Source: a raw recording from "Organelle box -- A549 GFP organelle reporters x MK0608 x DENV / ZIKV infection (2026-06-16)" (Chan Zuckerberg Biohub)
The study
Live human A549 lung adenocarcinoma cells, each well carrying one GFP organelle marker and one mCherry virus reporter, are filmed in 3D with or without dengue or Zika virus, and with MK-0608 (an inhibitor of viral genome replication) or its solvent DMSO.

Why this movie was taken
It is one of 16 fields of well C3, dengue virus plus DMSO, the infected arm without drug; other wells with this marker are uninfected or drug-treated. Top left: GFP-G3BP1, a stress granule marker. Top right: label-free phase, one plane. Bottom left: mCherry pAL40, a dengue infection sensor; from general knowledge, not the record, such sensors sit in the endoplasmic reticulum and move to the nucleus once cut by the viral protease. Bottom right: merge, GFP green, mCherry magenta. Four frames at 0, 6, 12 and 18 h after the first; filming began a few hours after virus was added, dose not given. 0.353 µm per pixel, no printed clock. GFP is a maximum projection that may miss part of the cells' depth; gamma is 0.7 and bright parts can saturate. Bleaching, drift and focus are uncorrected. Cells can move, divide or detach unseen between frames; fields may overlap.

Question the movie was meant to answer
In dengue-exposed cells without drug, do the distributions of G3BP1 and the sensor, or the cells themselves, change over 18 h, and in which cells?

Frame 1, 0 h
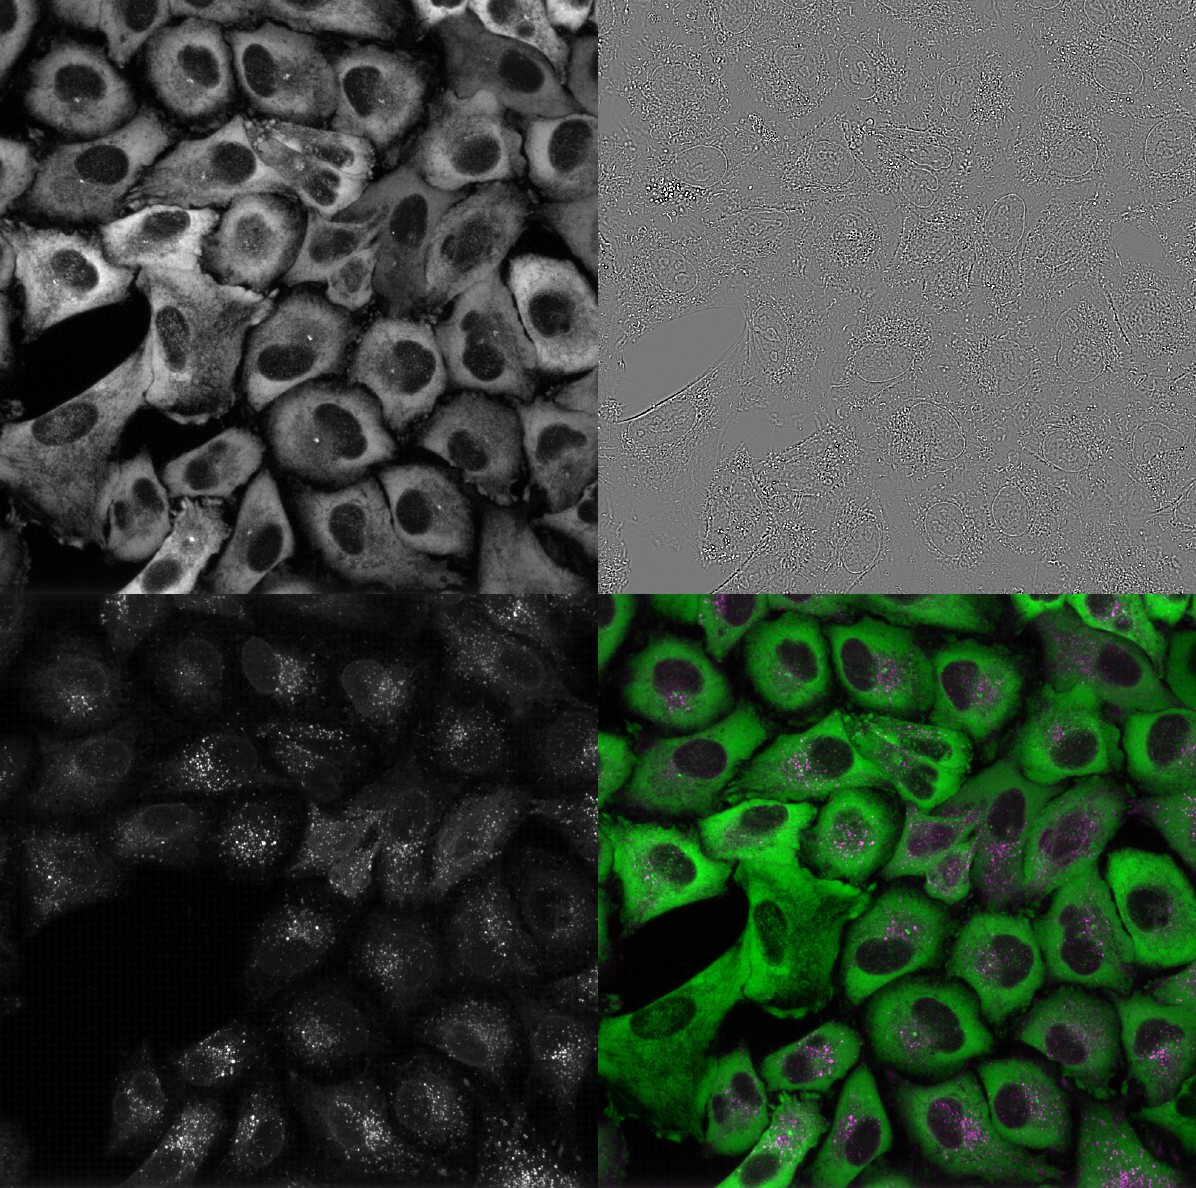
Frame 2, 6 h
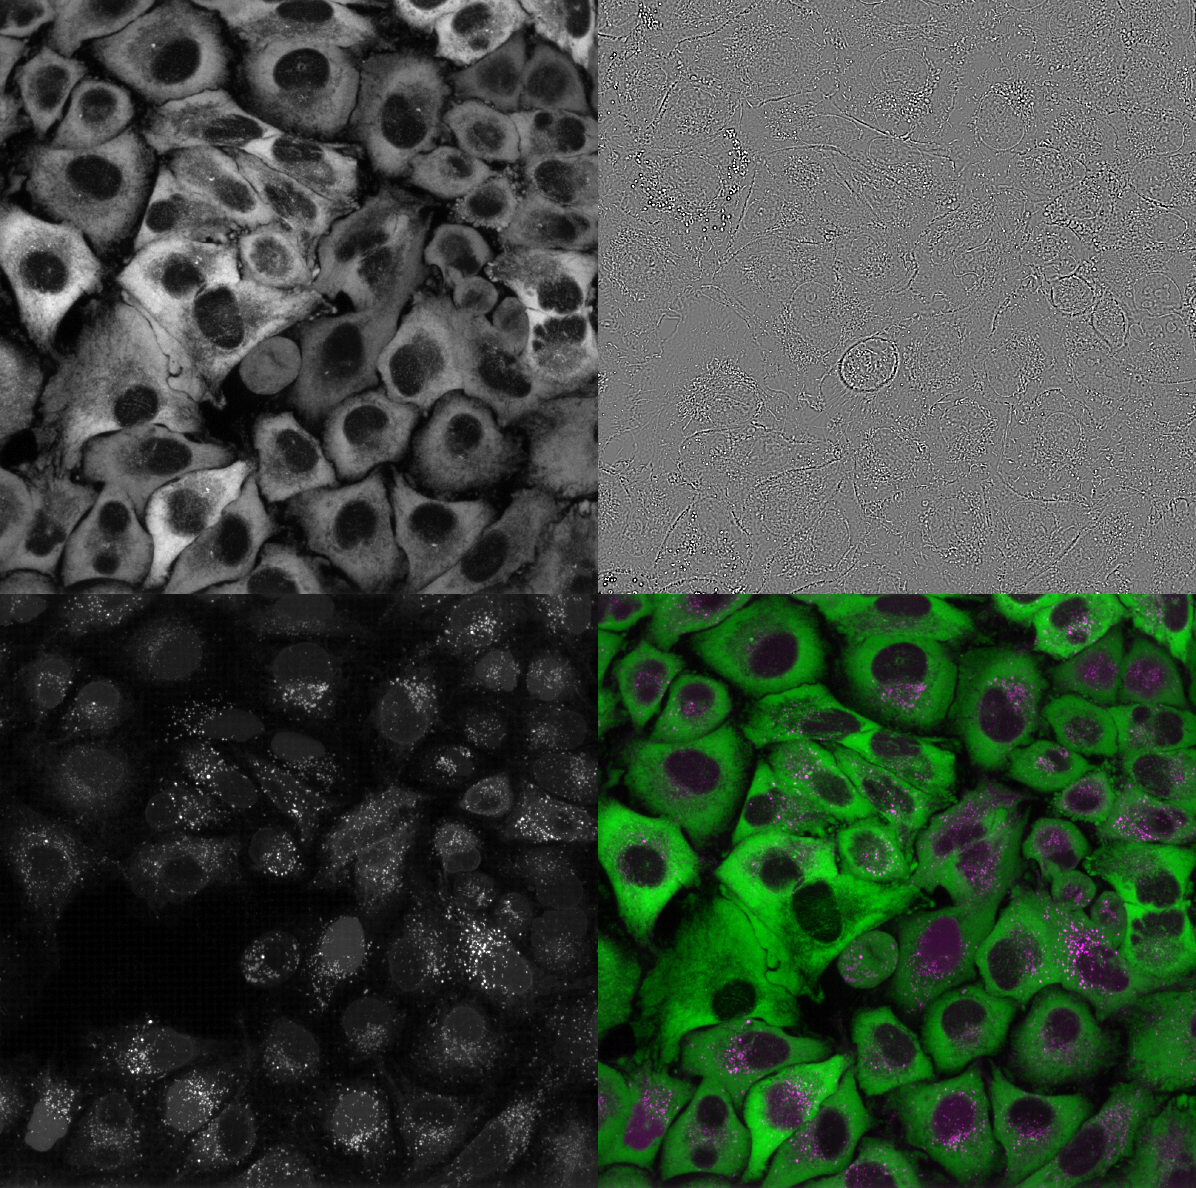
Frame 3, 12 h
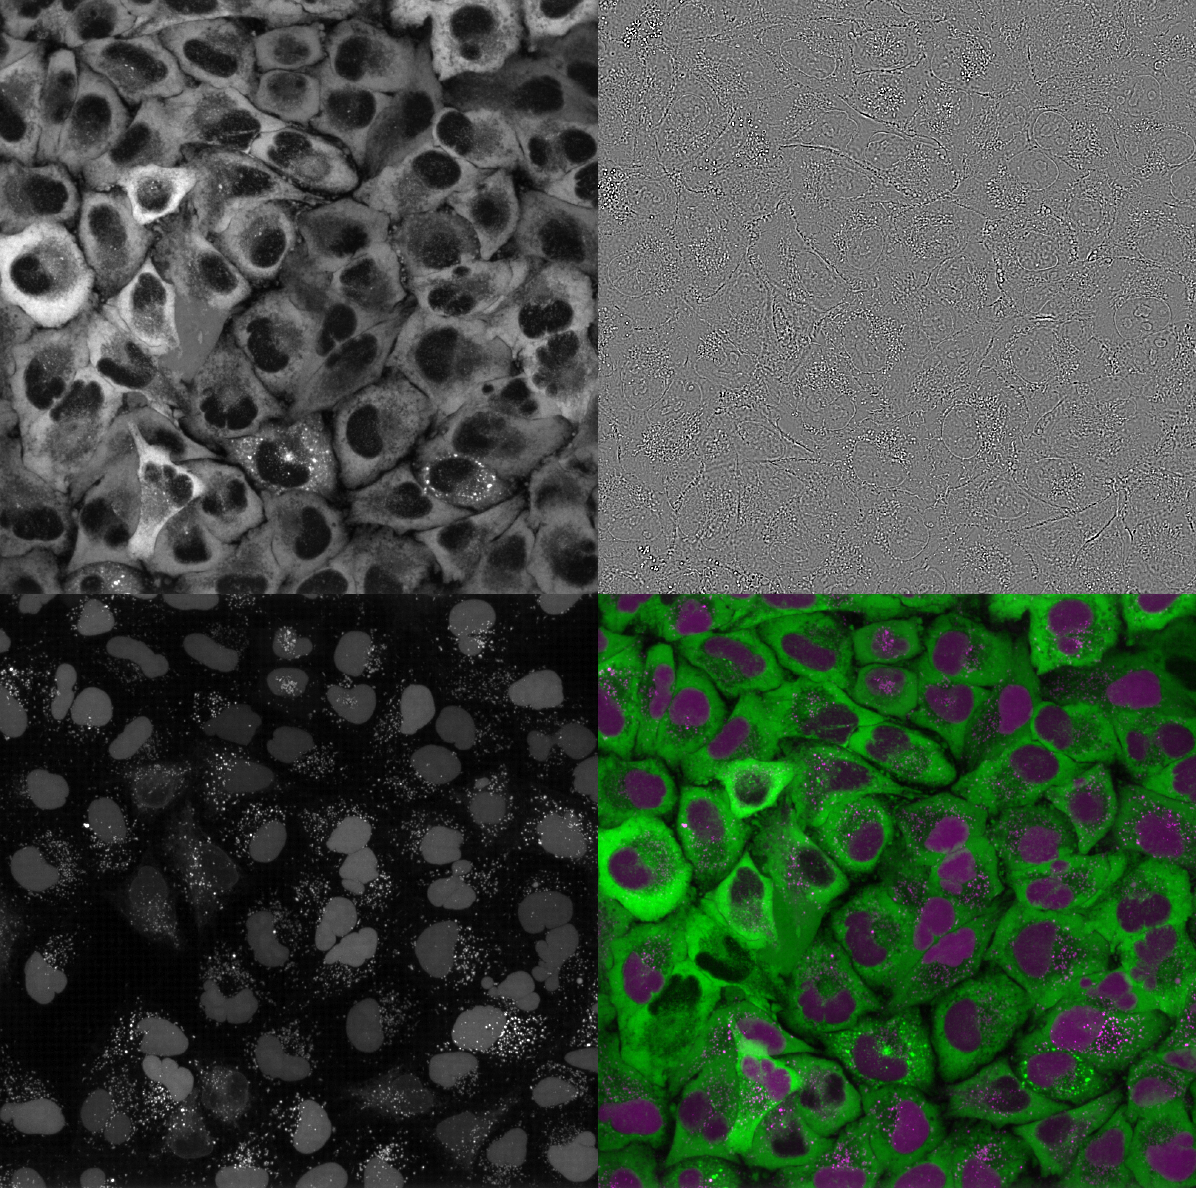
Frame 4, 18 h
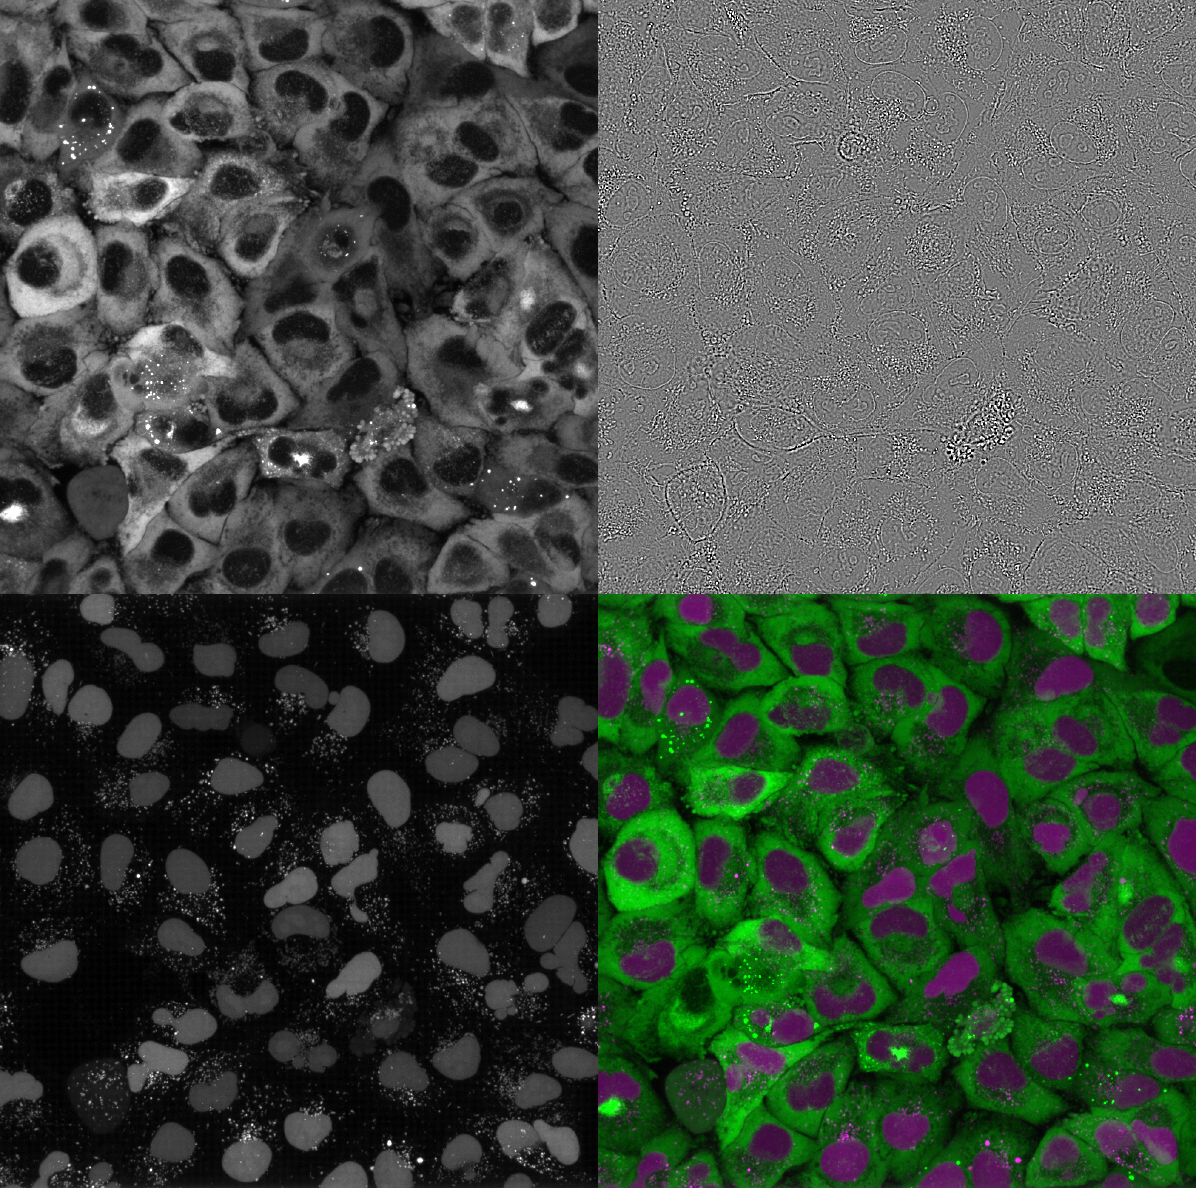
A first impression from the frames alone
G3BP1 may go from many scattered granules plus a small central focus to one large mass in the nuclear cleft. Seen: at 12 h one cell has many peripheral granules and a brighter focus over or beside the nucleus. At 18 h a cell at nearly the same place has one very bright irregular mass between nuclear lobes with few small granules around it, and other cells carry similar masses. Known: stress granules can fuse and move along microtubules, and an infected cell also has a perinuclear replication compartment. Inference: this could be a maturation sequence in which granules gather into the perinuclear region, or G3BP1 being recruited to viral RNA there. Identity between frames is unproven across a six-hour gap, and the mass lacks a molecular label.

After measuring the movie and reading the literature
Stress-granule protein masses beside nuclei in dengue-exposed cells
After 18 hours of filming, six cells in four dengue-exposed fields had a large bright mass of the stress-granule protein G3BP1 beside or between the lobes of the nucleus, but only two of the six probably had scattered granules six hours earlier, so it is not shown that granules gather into the mass.

What is missing comes first. The claim needs minute-scale tracking, a fusion test and labels for viral RNA, translation factors and aggresomes. None exists here, so whether granules gather into the mass, or G3BP1 is drawn to viral RNA, cannot be told.

What is seen: at 18 h, six cells in four dengue-exposed, no-drug fields of one well carry a large bright G3BP1 mass beside or between nuclear lobes: three in C3_3, two in C3_13, one in C3_11. C3_7 has only dimmer clouds or rings. None was seen in one uninfected and one MK-0608 field. By eye many nuclei in that drug field contain sensor, so relocated sensor and masses need not go together. One field per control cannot establish dependence on replication.

In the reader's cell, about 50 granules and a small focus at 12 h become a cleft mass with about 24 granules at 18 h. Granule excess falls 206 to 121; the focus rises 46 to at least 110, with 45% of mass pixels saturated. Nuclear area, sensor level and neighbours suggest one cell. A C3_11 cell behaves similarly (granules 122 to 24, focus 22 to at least 55).

The order is not general in this sample. Only 2 of 6 masses have a probable granule cell at 12 h; 3 of 6 have none in the matching or nearest cell and 1 is unclear. In the left C3_3 cell and in C3_13 the mass rises from about zero to about 200 while granule signal stays near the uninfected floor. Of four granule cells followed by eye, two had masses later, one kept granules and one lost them. The gap could hide a brief granule phase, so the sequence is neither proved nor excluded.

The maximum projection can stack granules from several depths into one apparent body, and saturation and downsizing merge detail. The budget is therefore not a mass balance. These effects do not easily create the large rise where no granules were visible, but some cell identities are uncertain.

The nearest paper opened is PMC13288479: West Nile and Zika replication vesicles form aggresome-like bodies at the microtubule-organising centre of A549 cells. G3BP1 also overlaps Zika replication sites, G3BP puncta overlap Japanese encephalitis dsRNA, and granule coalescence toward the nucleus is established. New here is only a live dengue description in six cells. mCherry is not consistently enriched in the bodies, giving no support for a sensor-rich compartment. I judge the masses real and infection-associated in these fields, with cause open and moderate interest.

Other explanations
Mechanism rivals overlap, so figures do not add to 1.
1. Stress granules moving along microtubules and merging (reader's first idea), as main source: about 30%. For: 2 of 6 histories, known behaviour (PMC3132543). Against: 3 of 6 histories and two granule cells without a mass.
2. Recruitment to viral RNA or replication organelles (reader's second idea): about 35%. For: published G3BP overlap with dsRNA in ZIKV and JEV; ring/cloud forms in C3_7. Against/untested: no viral marker; sensor not consistently enriched; absence with MK-0608 rests on one field.
3. Aggresome-like body, including tagged-protein aggregation: about 25%. For: site, shape, WNV/ZIKV aggresomes in A549 (PMC13288479). Against: none seen in one uninfected field with the same tag. Not tested.
4. Projection effect: granules at several depths near a folded nucleus, plus saturation and downsizing, drawn as one mass: about 15%. It could create the apparent single body; it does not easily explain a large rise in cells without granules at 12 h.
5. Dying or overlapping cells: about 7%; mass cells stay spread.
6. Different cells at 12 and 18 h: about 15% for the central cell, higher for edge cells.
7. Drift or mCherry bleed-through: about 2%.

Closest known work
NEAREST: PMC13288479 (opened, passages read): WNV and ZIKV replication vesicles cluster at the MTOC as aggresome-like bodies in A549; G3BP1 granules in ~30% of WNV-infected cells at 24 h. Same cell line and probably site; differs: other viruses, fixed cells, no G3BP1 mass in passages read. Its Fig. 2J caption (G3BP1, dsRNA, NS3) may bear on this.
PMC6613768 (opened, passages): G3BP1 strongly colocalises with replication sites in ZIKV-infected Huh7; few stress granules. Fixed.
PMC8857493 (opened, passages): G3BP puncta overlap dsRNA beside convoluted membranes in JEV infection. Fixed.
PMC3132543 (opened, passages): review; granules coalesce along microtubules toward the nucleus, the reader's proposed sequence.
PMC10830107 (opened, passages): G3BP1 condenses WNV, ZIKV and SARS-CoV-2 RNA.
Abstract only: PMC3216988, PMC12968617. PMC4054376 (TIA-1 at TBEV sites) not opened.
LEFT AS NEW: only the live dengue/A549 description of large G3BP1 bodies with differing 12 h histories, in six cells.

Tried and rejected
Local-median detector: 80-96 "big" hits per frame, mostly cell bodies; discarded. Percentile detector flagged bright small cells in controls; its A3_7 (142,445) and D3_2 (209,447) hits were viewed and are bright cells or edges. Its 18 h puncta counts: C3_3 169, C3_7 90, C3_11 96, C3_13 211; A3_7 33, D3_2 66, so D3_2 is not free of granules (a few granule cells). Contrast detector run on all 24 frames: below 3x it is unspecific (4-6 hits at 18 h in each control); at >=3x it also hits 0 h infected frames (bright cell edges), A3_7 12 h once at an image edge (3.8x) and D3_2 12 h once at 3.0x, so specificity rests on visual review; only the first 60 hits were drawn, and those control hits were not. Its nuclear mCherry count (188 objects in the four infected fields at 18 h, but 46 in uninfected A3_7) does not measure sensor cleavage and is not used as a denominator. First budget gave the central cell a rising total (209 to 282) because it merged a 642-px cytoplasm patch; replaced by top-hat. Implausible registration jumps (C3_3 0-6 h, A3_7 12-18 h) not used. No second infected well was available.

